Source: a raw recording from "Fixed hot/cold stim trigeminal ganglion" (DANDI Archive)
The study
The authors use two-photon calcium imaging in larval zebrafish while flowing water is warmed and cooled in a fixed sequence, to study how neurons respond to heat and cold. The trigeminal ganglion holds the somatosensory neurons of the head.

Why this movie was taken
It is one of several planes (index 1) from fish 97, 6 days old, nac -/-; Elavl3-H2B:GCaMP6s, each with its own run; it was not selected for its content. The nuclear sensor brightens as calcium rises in neurons. Single panel aimed at the trigeminal ganglion; neighbouring brain and ganglia may be included. Each frame averages 13 raw frames (5.4 s), so brief events are blurred; 0-1073 s, 0.434 µm per pixel, lightly smoothed, fixed contrast. No motion or bleaching correction; sideways or depth shifts can mimic activity. Water temperature: 24.8 °C at 0 s, 19.2 at 78 s, 25.0 at 105 s, 24.2 at 137 s, 30.3 at 163 s, 28.7 at 196 s, 33.5 at 226 s, about 32 until 318 s, 19.0 at 416 s, 18.3 at 499 s, 24.8 at 544 s, 25.4 at 628 s, 31.9 at 665 s, 31.6 at 737 s, 25.6 at 812 s, 24.4 at 869 s, 18.8 at 925 s, 18.3 at 971 s, 28.3 at 1023 s, 25.4 at 1053 s, 30.7 at 1073 s.

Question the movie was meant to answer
Does fluorescence in any cells change with water temperature, and if so where and when?

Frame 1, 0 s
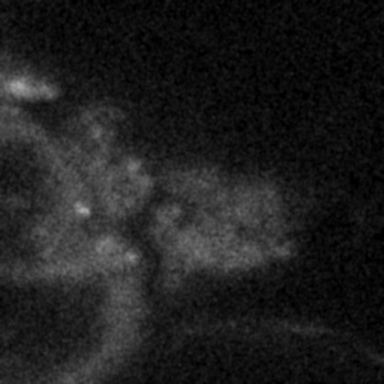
Somatosensory neurons of the trigeminal ganglion carry the head's warmth, cold, touch and noxious signals. Each sends one branch to the skin and another into the hindbrain. In other work, thermosensitive TRP channels in skin endings convert temperature into depolarisation and spikes, with some neurons tuned to heating and others to cooling. Spikes let calcium in through voltage-gated channels, and the calcium reaching the nucleus brightens H2B-GCaMP6s. This nuclear sensor lags and smooths firing, so it shows sustained drive better than single spikes.

The compact lobe of packed, dim nuclei is probably the ganglion, and the dark cleft beside it separates it from more medial tissue, which may include brain or a neighbouring ganglion. The dark hollows bordered by labelled bands there could be neuropil or other tissue lacking neuronal nuclei; this plane alone cannot settle it.

At 24.8 °C, before the first cooling, most of the lobe's neurons glow faintly and evenly, consistent with low resting calcium. A few brighter spots lie mainly in the medial tissue, but one frame cannot separate activity from high sensor expression. The coming cooling and warming steps will test whether particular neurons follow absolute temperature, its rate of change, or neither; repeated steps help separate responses from drift.

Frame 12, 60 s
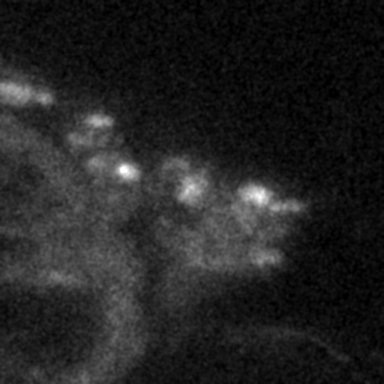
A small subset of the lobe's neurons probably enters sustained firing as the water cools toward 19.2 °C at 78 s, raising nuclear calcium while most neighbours stay dim. A nucleus at the lobe's outer edge already brightens at 11–22 s, before the water has cooled much, but the tissue is still settling then. Brightening is strongest after about 38 s: this outer-edge nucleus and a nucleus medial to the cleft intensify first, then a group in the upper lobe by 60 s. A spot at the lower outer corner gains little. This progressive rise suits a slow nuclear sensor reporting continued drive. Zebrafish lack the gene for TRPM8, the main mammalian cold channel (PMC4614861), so the cold transducer here remains open.

The tissue also shifted in depth: medial spots present at 0 s were gone by 11 s and outlines changed until about 38 s, so those spots reveal little about activity. From 49 to 60 s the outlines hold steady while the cells keep brightening, which favours real calcium entry. Cooling tuning stays provisional until rewarming.

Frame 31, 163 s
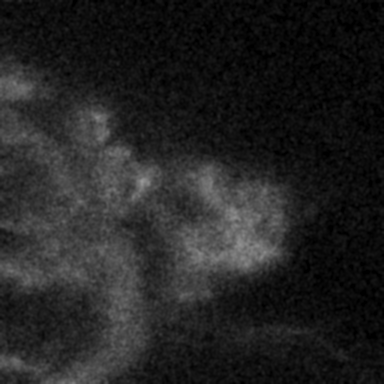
The cooling-driven neurons appear to lose their drive as the water rewarms. The outer-edge nuclei, the upper-lobe group and the nucleus medial to the cleft are brightest around 71–82 s, near the 19.2 °C minimum. The upper-lobe group dims first, clearly by 93 s; the nucleus medial to the cleft holds until then and falls by 98–103 s. The tissue shifts slightly meanwhile, but calcium clearance after reduced firing is the likeliest cause. The farthest medial group instead peaks at 93–98 s and outlasts them, fading by 131 s, and a spot beside the medial hollow lights up only at about 76–98 s. Their drive may start later or persist longer.

An outer-edge nucleus brightens again at 142–152 s, in the place of the earlier cooling cell. This follows a mild dip from 25.3 °C at 115 s to 24.2 °C at 137 s, so a second cooling response is more likely than a heat response. By 163 s, at 30.3 °C, the lobe is broadly brighter, but its shape has changed: many neurons may be gaining calcium, or other nuclei have entered the plane.

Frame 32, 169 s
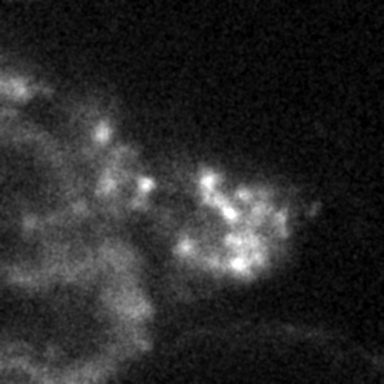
Many of the ganglion's neurons now carry high nuclear calcium, probably because they have fired strongly as the water reached about 30 °C. Within one 5.4 s step, nuclei along the lobe's upper medial edge, at its medial corner and in its core and lower part become bright. These are mostly not the upper-lobe cells that loaded during cooling, so this looks like a different population. Medial tissue brightens too, including two compact spots beside the cleft, but much less than the lobe, which argues against a uniform gain in signal.

The upper-edge chain and the spot nearest the cleft were already faintly visible at 163 s in nearly the same places, making a real calcium rise there more likely. However, the lobe's lower medial extension has disappeared and the medial band has changed shape, so a depth shift overlaps with the rise and may have brought some other nuclei into view. Heat may have made the fish move, with the neurons firing before or during the movement, but the frames cannot order the two. A repeat at a later warming would test heat tuning.

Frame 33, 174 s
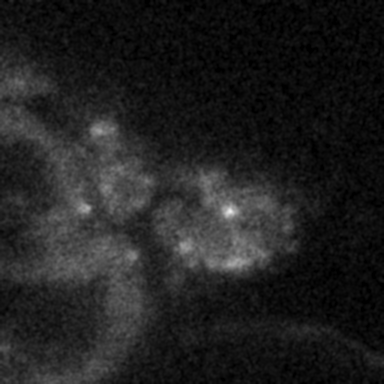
The ganglion's loaded neurons have lost much of their brightness, probably through calcium clearance and movement together. The water is still at its plateau, 30.4 °C. Within 5.4 s most of the lobe drops to moderate brightness, its medial part reappears, and a rounded group of nuclei replaces the bright spot medial to the cleft. These changes in contour point to a movement in depth. Clearance may still account for much of the fall: in another plane recorded from this fish, similar lobe-wide brightening in warm water fades almost completely within 5–11 s while the outlines hold. Firing therefore need not have continued while the water stayed hot.

A nucleus at the lower end of the upper-edge chain stays bright in the same place, and the medial-corner nucleus and lower rim remain visible but weaker. These are the best candidates for strongly driven cells with lingering calcium. Two small medial spots appear alongside the changed outlines, so they cannot be called new responses.

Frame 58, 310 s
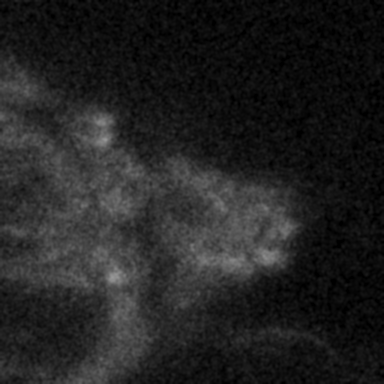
The ganglion fires in brief, lobe-wide bursts in warm water rather than holding high calcium. Two follow the 169 s event: a moderate one at 229 s, just as the water peaks near 33.5 °C, and a stronger one at 256 s, at about 32 °C. Each lights the core, lower rim and upper-edge chain, the same parts as at 169 s, and is largely gone by the next frame. At 256 s the medial contours closely match those of quiet frames such as 272 s, so a depth shift alone is a poor explanation. Intermittent firing tied to heat, perhaps with struggling, is more likely than a signal that tracks temperature. Between bursts the lobe is dim.

Just medial to the cleft, nuclei brighten in turn at 180–196 s after the first burst. Single nuclei at the upper edge (196 s), mid-lobe (218 s) and near the upper medial edge (267 s) are bright at different positions, so they are probably different cells; the last also lit in the 256 s burst and may simply be clearing.

Between 289 and 310 s, nuclei at the lower outer corner and a medial pair brighten modestly. A spot beside the medial hollow appears at 305–310 s, although no cooling has begun.

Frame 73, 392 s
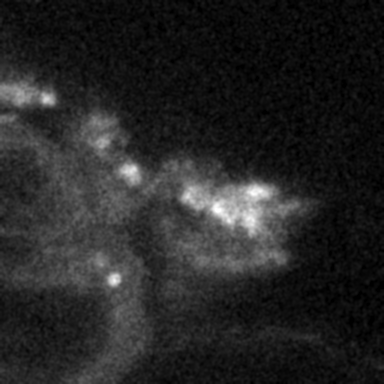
A cooling-sensitive population in the ganglion is probably firing again, with nuclear calcium building as the water falls from about 32 °C at 318 s toward 19.0 °C at 416 s. One mid-lobe nucleus starts earlier: it becomes intense at 316 s, while the water is still at 31.8 °C, during another brief lobe-wide brightening. It also lit in the 256 s burst. Its onset is therefore not a response to cooling, although it stays bright throughout the fall and cooling may sustain it. The spot beside the medial hollow is likewise bright at 310–321 s, fades by 338–349 s, then returns from about 359 s as the water cools.

The upper-lobe neighbours join only from 365 s and are much brighter by 392 s, suggesting that they need cooler water or longer drive. The nucleus medial to the cleft and the farthest medial group also strengthen by 381–392 s. Much of this pattern repeats the first cooling, and the lower lobe stays dim while outlines largely hold, so cooling tuning is now better supported than drift or a general gain in signal.

The lower outer corner does not brighten further with cooling. The medial pair strengthens early in the fall, so its proposed warm drive looks weaker.

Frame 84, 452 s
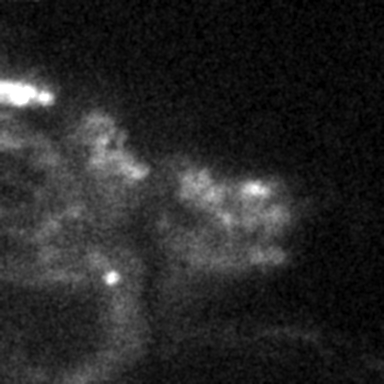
Many of the cooling-driven neurons in the ganglion are probably adapting: their nuclear calcium peaks as the temperature fall ends, then declines although the water stays cold (19.0 °C at 416 s, 18.3 °C at 499 s). The upper-lobe group and the nucleus medial to the cleft are brightest around 403–425 s and clearly dimmer by 441–452 s. This suits cells driven mainly by the cooling itself, through channel desensitisation or reduced spiking. The 163 s note credited rewarming for their dimming, but adaptation could have contributed.

Other cells hold their calcium. One upper-edge nucleus stays bright, as does the spot beside the medial hollow, and the farthest medial group keeps strengthening through 452 s. That group also peaked late in the first cooling, so it may follow sustained cold or integrate input slowly.

The lobe's outer tip and the medial contours change from about 430 s, so a depth shift probably exaggerates some of the fading.

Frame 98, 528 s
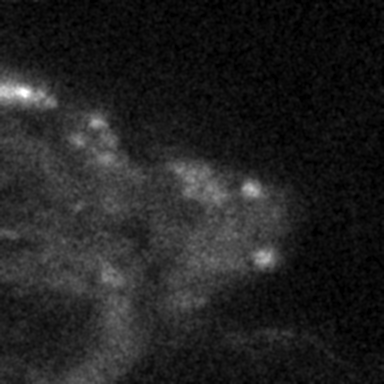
Sustained cold drive in the farthest medial group is probably ending as the water rewarms (18.3 °C at 499 s, 24.8 °C at 544 s). Its nuclei stay very bright through 490 s, long after the temperature fall ended, then dim from about 501 s and clearly by 528 s. Repeating the first cycle's late fade, this supports a response to maintained cold, or slow integration, over a brief response to cooling onset. The spot beside the medial hollow instead weakens from about 468–479 s while still cold, more like adaptation.

The upper-edge nucleus does not fade steadily: it dims by 474 s, regains its full brightness by 501 s and holds it to 517 s before falling. The tissue was displaced until about 485 s, so refocusing probably explains the dip; the cell may have stayed loaded throughout the cold hold.

The lower outer corner nucleus brightens from about 490 s to 528 s as other cells dim. With its earlier rise in warm water, this makes it a candidate for warming drive, but its shape and the lobe's lower contour also change.

The group medial to the cleft resolves into separate nuclei by 501 s before fading, and a medial spot seen at 463–479 s vanishes by 490 s as the surrounding contours change.

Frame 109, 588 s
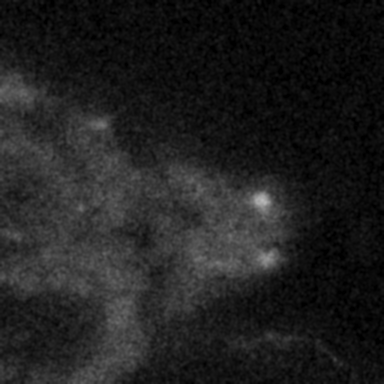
The ganglion's cold-driven neurons have largely lost their calcium load now that rewarming is complete (24.8 °C at 544 s) and the water is holding near 25 °C. The farthest medial group dims steadily from 528 to 566 s, leaving only a weak glow at 588 s. This matches its late fade after the first cooling and fits clearance after cold drive ends. The upper-lobe group fades sooner, mostly by 539 s, though the lobe's outline changes in that step.

Medial to the cleft, two nuclei brighten at 539 s and dim by 550 s. They may be giving a brief burst during rewarming, but a passing focus shift is equally plausible.

The lower outer corner nucleus stays bright long after warming stops and weakens only modestly, so warming rate alone does not explain it; slow decay or sustained activity may.

At 588 s a nucleus on the outer edge is newly bright without a temperature step. It lies outward of the upper-edge nucleus that faded by 566 s, so it is probably another cell, firing spontaneously or entering the plane.

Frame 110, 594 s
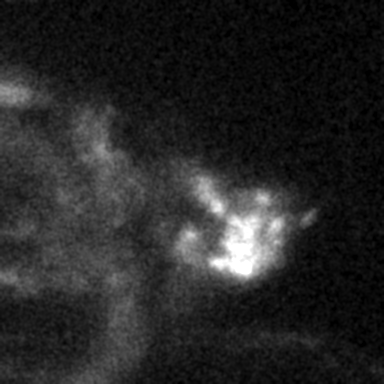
Many of the ganglion's neurons now become heavily loaded with calcium, but no temperature step explains it: the water is holding near 25 °C. Within 5.4 s the core and lower lobe go from dim to intensely bright, together with a chain along the upper medial edge and a cluster at the medial corner. Medial tissue brightens little, and its contours remain close to those at 588 s. A mass of bright nuclei sliding into view should have changed them more, so strong, near-synchronous firing is the better explanation.

The lobe's lower medial extension weakens slightly, so a small shift probably accompanies the burst. One guess is that the larva struggled, straining the skin of its head and firing touch-sensitive neurons. A stimulus not listed in the record is also possible. A spot remains where the outer-edge nucleus was, and the lower outer corner nucleus is lost in its neighbours' glow.

This closely resembles the 169, 229 and 256 s patterns. Heat is therefore not required to fire this population, even though the earlier bursts came in warm water.

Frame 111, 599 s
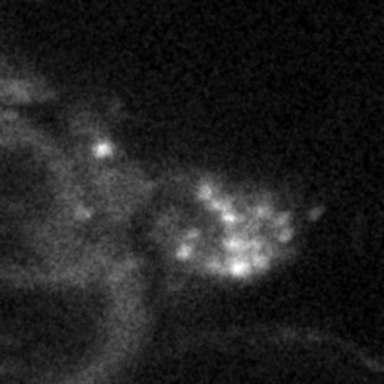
Many of the ganglion's neurons still carry high nuclear calcium from the 594 s burst, although the water is holding near 25 °C. The upper-edge chain, the lower rim and the nuclei at the medial corner remain bright and now separate into individual cells, with dimmer neighbours between them. This patchiness fits strong recruitment of a subset of neurons. The same nuclei stay bright through a marked change in contours, which favours real activation over a chance view of loaded cells. The trigger could still be touch or strain during a movement, but no movement of the whole fish is visible.

The lobe as a whole has lost roughly half of its added brightness in 5.4 s. Calcium clearance and refocusing probably share this fall: the lobe has moved slightly outward, the medial hollow has reappeared, and this is the largest shift in the event so far. It follows the burst rather than starting it.

One nucleus medial to the cleft is newly intense where the tissue was only faintly bright at 594 s. It may be a cell joining the same event, or one brought into focus; without a temperature step, it cannot be called a thermal response.

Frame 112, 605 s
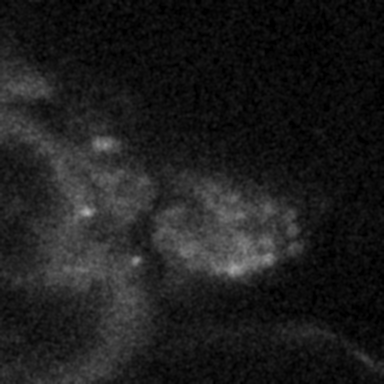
The ganglion's neurons are losing their calcium load about 11 s after the burst, while the tissue also moves again. At a steady 25 °C or so, the upper-edge chain and medial-corner nuclei lose their brightness within 5.4 s. At the same time the lobe's medial part and the rounded group across the cleft become distinct, and the outer-edge nucleus vanishes. Falling calcium would not reshape the tissue, so clearance and a depth shift act together here, as they probably did at 174 s.

Part of the lower rim stays brightest, so it may hold neurons with lingering calcium. Across the cleft, the intense nucleus gives way to a weaker, elongated spot, possibly the same cell clearing or a different one.

This repeats the 169–174 s sequence without heating, so heat is not needed to set it off. The shift still does not explain the onset, because the burst began while the medial contours were little changed. A synchronous burst linked to movement, with displacement following, fits the order seen here.

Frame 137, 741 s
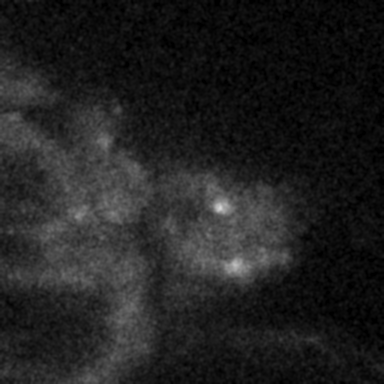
The ganglion responds to sustained warmth with scattered single-cell activity and then another brief lobe-wide burst. The lobe is dim through 648 s, and heating from 25.4 °C at 628 s to 31.9 °C at 665 s brings no immediate broad recruitment. At 675 s only a faint outer-edge nucleus stands out. By 697 s, near 32 °C, it is joined by an upper outer nucleus, one on the lower rim and one at the upper medial corner. The first three persist at 719 s with similar outlines, favouring real calcium entry. The upper outer nucleus lies where the earlier cooling cell was, so its activity here may not be warm tuning.

At 724 s the core, lower rim and upper-edge chain flash together, as at 229 and 256 s, and the core dims again by 730 s. The medial contours at 724 s match quieter frames nearby and change only afterwards, so this is probably firing rather than exposure. The lower-rim nucleus jumps in the burst and is still bright at 741 s. A nucleus in the upper mid-lobe lights in the burst, weakens and is intense at 741 s, in the place of the cell lit at 256 and 316 s. The outer pair is lost as the outer contour changes.

The cold-driven medial groups show no comparable rise.

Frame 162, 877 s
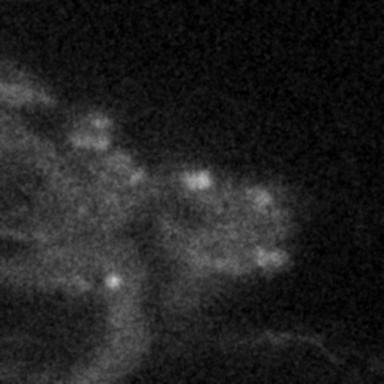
Cooling alone seems to recruit some of the ganglion's neurons, even without cold water, as it falls from 31.6 °C (737 s) to 25.6 °C (812 s). A last lobe-wide burst comes first, at 768 s and 29.9 °C: the core, lower rim, upper edge and mid-lobe nucleus brighten together for about one frame. The mid-lobe nucleus, dim at 763 s, dips after this burst, then climbs again to about 806 s with an upper-lobe neighbour and the nuclei medial to the cleft. Outlines largely hold during this slower rise, favouring real calcium entry. Because the mid-lobe cell also fires in warm bursts, it is not a pure cooling detector.

Near 25 °C, the lobe cells fade by 833 s and the medial ones more slowly, fitting adaptation to a temperature change. The farthest medial group does not peak with them: it rises only weakly and late, to about 844–866 s, far below its level in cold water. Cooling can therefore engage it, but strong drive appears to need colder water or a longer fall. The spot beside the medial hollow strengthens until about 844 s.

The lower-rim nucleus fades after 768 s. By 877 s, early in the next cooling, upper-edge and outer nuclei and the lower outer corner brighten, but contours also change, so focus may contribute.

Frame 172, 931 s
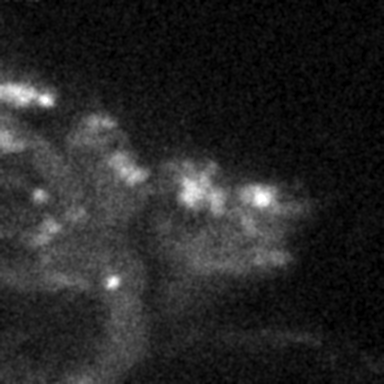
The ganglion's cold-driven neurons load with calcium again as the water falls from 24.4 °C at 869 s to 18.8 °C at 925 s, joining in sequence. The upper outer nucleus rises sharply by 888 s, early in the fall, and stays bright. The upper-edge pair grows into a multi-cell cluster by 904 s, when the farthest medial group also strengthens; the nuclei just medial to the cleft build up to 915–931 s. The staggering suggests different thresholds or integration times. The lower lobe stays dim and the lower outer corner weakens, so this is selective recruitment. It makes the upper brightening at 877 s more likely an early cooling response than a focus effect.

The spot beside the medial hollow dips by 904 s, then exceeds its earlier level by 920 s, perhaps a delayed cold drive. Several deeper medial cells appear between 920 and 931 s. They could be brain neurons receiving cold input, but medial contours change too. The lobe's outer tip also shifts around 904 s, so focus may add to the cluster's growth.

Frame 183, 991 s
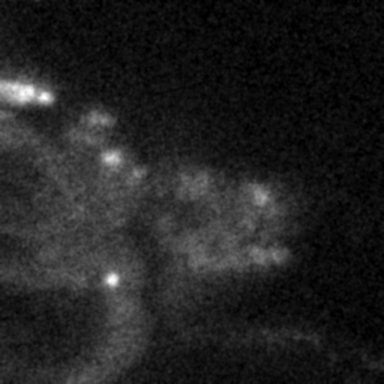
The ganglion's cold-driven neurons probably adapt while the water stays cold (18.8 °C at 925 s, 18.3 °C at 971 s), then lose more calcium as rewarming begins. The upper-lobe cluster dims markedly by 953 s, well before rewarming, and is only a faint patch by 991 s. The upper outer nucleus declines more gradually. Just medial to the cleft, one nucleus brightens to about 953–959 s while its neighbour fades, so their drive may differ in duration.

The farthest medial group stays very bright to 991 s, again fitting slow integration or persistent drive. The spot beside the medial hollow also holds, unlike its weakening during the second cold hold, so its adaptation is not consistent.

The deeper medial cells vanish by 942 s, partly return at 970–980 s and vanish again as contours alternate, so the cold input suggested at 931 s now looks less likely than focus changes. The upper cluster is dimmer even when similar contours return, supporting a real calcium fall there.

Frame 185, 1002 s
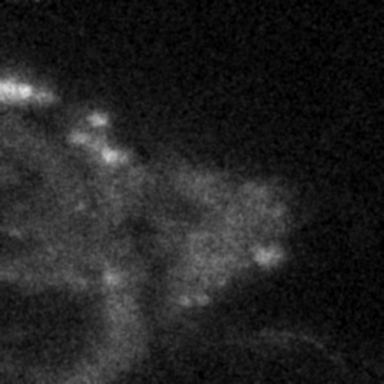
The ganglion's cold-driven neurons are probably losing their drive as the water warms quickly (18.3 °C at 971 s, 28.3 °C at 1023 s), but a depth shift overlaps with this. The upper outer nucleus gives the best evidence: it fades clearly by 997 s, when the lobe's outline has changed only modestly, and is lost in its neighbours' glow by 1002 s. The farthest medial group dims only slightly, keeping its late-fading habit.

The spot beside the medial hollow drops from compact and bright to a weak blur within the last 5.4 s. That is probably too fast for calcium clearance alone, and the lobe's lower part has just extended, so defocus is likely. The nuclei just medial to the cleft sharpen into a brighter chain, which also suits refocusing better than renewed cold drive.

The lower outer corner brightens again during rewarming, as at 528 s, which modestly supports warming drive. Two small nuclei on the newly extended lower edge probably entered the plane.

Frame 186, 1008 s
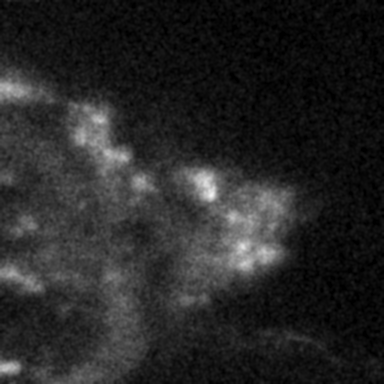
Many of the ganglion's neurons load with calcium during rapid rewarming (18.3 °C at 971 s, 28.3 °C at 1023 s), in another sudden lobe-wide burst. Within 5.4 s the lobe brightens by about a quarter: an elongated cluster at its upper medial edge becomes intense, two nuclei appear just inward of the lower outer corner, and the core brightens. The lower outer corner nucleus and the lower-edge pair keep their places, and the medial contours remain fairly similar to those at 1002 s, so real firing is more likely than mere exposure of other nuclei.

A small shift still accompanies it. The chain beside the cleft broadens into a block of nuclei, and bright strips appear along both borders of the hollow; these could be refocused tissue or brain neurons joining the event. The farthest medial group continues the fall begun as rewarming started, at a pace like its earlier fade, and needs no change of focus.

The core and upper-edge pattern recalls the earlier bursts, although it resembles them less closely than they resemble one another. Fast warming may have driven it directly or through a struggle that also fired touch-sensitive cells.

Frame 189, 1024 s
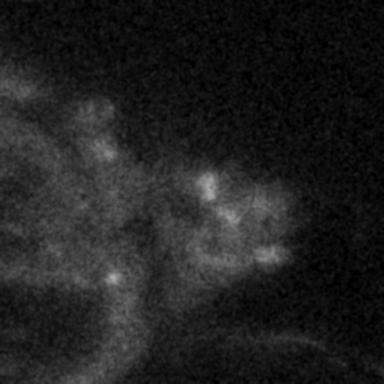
Several of the ganglion's neurons that loaded with calcium in the 1008 s burst are now clearing it. By 1013 s the medial contours have largely returned to their earlier form, yet a compact nucleus at the upper edge stays intense and a weaker neighbour stands out beside it. Both then fade stepwise to 1024 s with outlines nearly fixed, at a pace suited to calcium clearance after firing stops. The lower rim dims alongside them. A nucleus medial to the cleft is brightest at 1013 s, then falls by 1024 s; slight residual drift could add to so shared a decline.

The water is still warm (28.3 °C at 1023 s), so these cells do not follow absolute warmth. A brief response to the warming rate or a touch-driven burst both remain possible. Their persistence once the contours settle supports real calcium entry at 1008 s.

The lower outer corner nucleus holds up better than its neighbours, again modestly favouring warm drive. The spot beside the medial hollow reappears, supporting the earlier view that it had only lost focus.

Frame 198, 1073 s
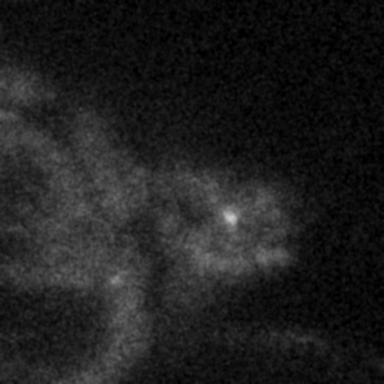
One mid-lobe neuron probably enters strong firing at the end of this interval, as the water warms from 25.4 °C at 1053 s to 30.7 °C. Its nucleus is faint at 1040 s, becomes distinct during mild cooling at 1046–1051 s, weakens a little, then rises steeply from 1067 to 1073 s. It may respond to warming, respond to both directions of change, or fire spontaneously; its neighbours stay dim, so a general gain in signal is unlikely. It lies a few micrometres from the mid-lobe cell that brightened around 316 and 806 s, so it is probably a different one.

The upper outer nucleus gives a cleaner cooling response. It starts to brighten near 1051 s, peaks at about 1062 s, some 9 s after the mild minimum, and fades by 1073 s. A slow nuclear sensor would lag by about this much. The same nucleus behaved similarly after the mild dip at 137 s and early in the cooling at 888 s. Some drift during this time could add to the change.

The upper-edge pair continues to clear its calcium and is essentially lost by 1046 s, while the medial cold-driven groups fade by 1035 s. The lower outer corner nucleus weakens by 1073 s despite warming, so the warm drive I favoured at 1024 s looks less likely.

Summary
Somatosensory neurons of the trigeminal ganglion carry temperature signals from the head's skin to the hindbrain, and nuclear GCaMP6s reports their drive with a lag. A small upper-lobe population and groups medial to the cleft repeatedly loaded with calcium during cooling: by 60–76 s, 365–425 s, about 806 s and 888–931 s. The upper-lobe cells usually faded first, sometimes while the water was still cold (by 452 and 953 s), which suggests adaptation. The farthest medial group, perhaps outside the ganglion, responded strongly only in cold water and stayed bright through the long cold holds (to 490 and 991 s).

The core, lower rim and upper-edge chain behaved differently: they brightened together in bursts of about one or two frames at 169, 229, 256, 316, 724 and 768 s, all in water near 30–33 °C, at 1008 s during fast rewarming, and at 594 s near a steady 25 °C. The tissue often moved at about the same time, but most bursts began with medial contours close to those of quiet frames. They are probably real, near-synchronous firing, more frequent in warmth and perhaps linked to struggling.

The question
Yes. For cooling, upper-lobe neurons and the nuclei medial to the cleft brighten during four large temperature falls and later fade; the farthest medial group does so clearly in the three that reach cold water. Frames at 76, 392–425, 806 and 904–931 s show this best, against the dim 310 and 1073 s frames. The upper outer nucleus also brightens after the mild dips at 137 and 1053 s. For heating, the change is intermittent: seven of the eight lobe-wide bursts fall in warm or rapidly warming water, while the lobe is dim between them, so they do not track temperature smoothly. Another plane recorded from this fish shows the same pattern, with bursts only in water of about 29 °C or more and steady outlines. The 594 s burst shows that heat is not required. Evidence for warm-tuned single nuclei, such as the lower rim at 697–741 s, remains weak, since that nucleus also takes part in the bursts. Depth shifts prevent secure tracking of every cell.

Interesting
1. Cooling from 31.6 to 25.6 °C recruits lobe cells at 806 s, whereas rest near 25 °C does not sustain them. They may encode relative cooling after adapting to warmth. Moderately confident, although the brightest cell had already fired in warm bursts; test with equal steps from several baselines and varied ramp rates, using volumetric tracking.

2. Cold-driven cells differ in timing: the upper lobe fades early, while the farthest medial group persists and needs colder water. This could separate change from sustained-cold signals, perhaps between ganglion and brain. Moderately confident in the timing, unsure of the identities; test with a ganglion-specific label, a faster cytosolic sensor, and ganglion ablation to see whether the medial response is lost.

3. The bursts recruit largely the same part of the lobe each time, and mostly not the cooling cells. These may be heat nociceptors whose firing provokes a struggle, or touch neurons fired by a struggle that heat makes more likely. Moderately confident that the firing is real, unsure of its cause. A burst also occurs at 594 s in one separate run from this fish but not in another, so chance or an unlisted stimulus is possible there. Test with tail tracking, faster frames to order firing and movement, paralysis, a calcium-independent nuclear label, and gentle touch at constant temperature.

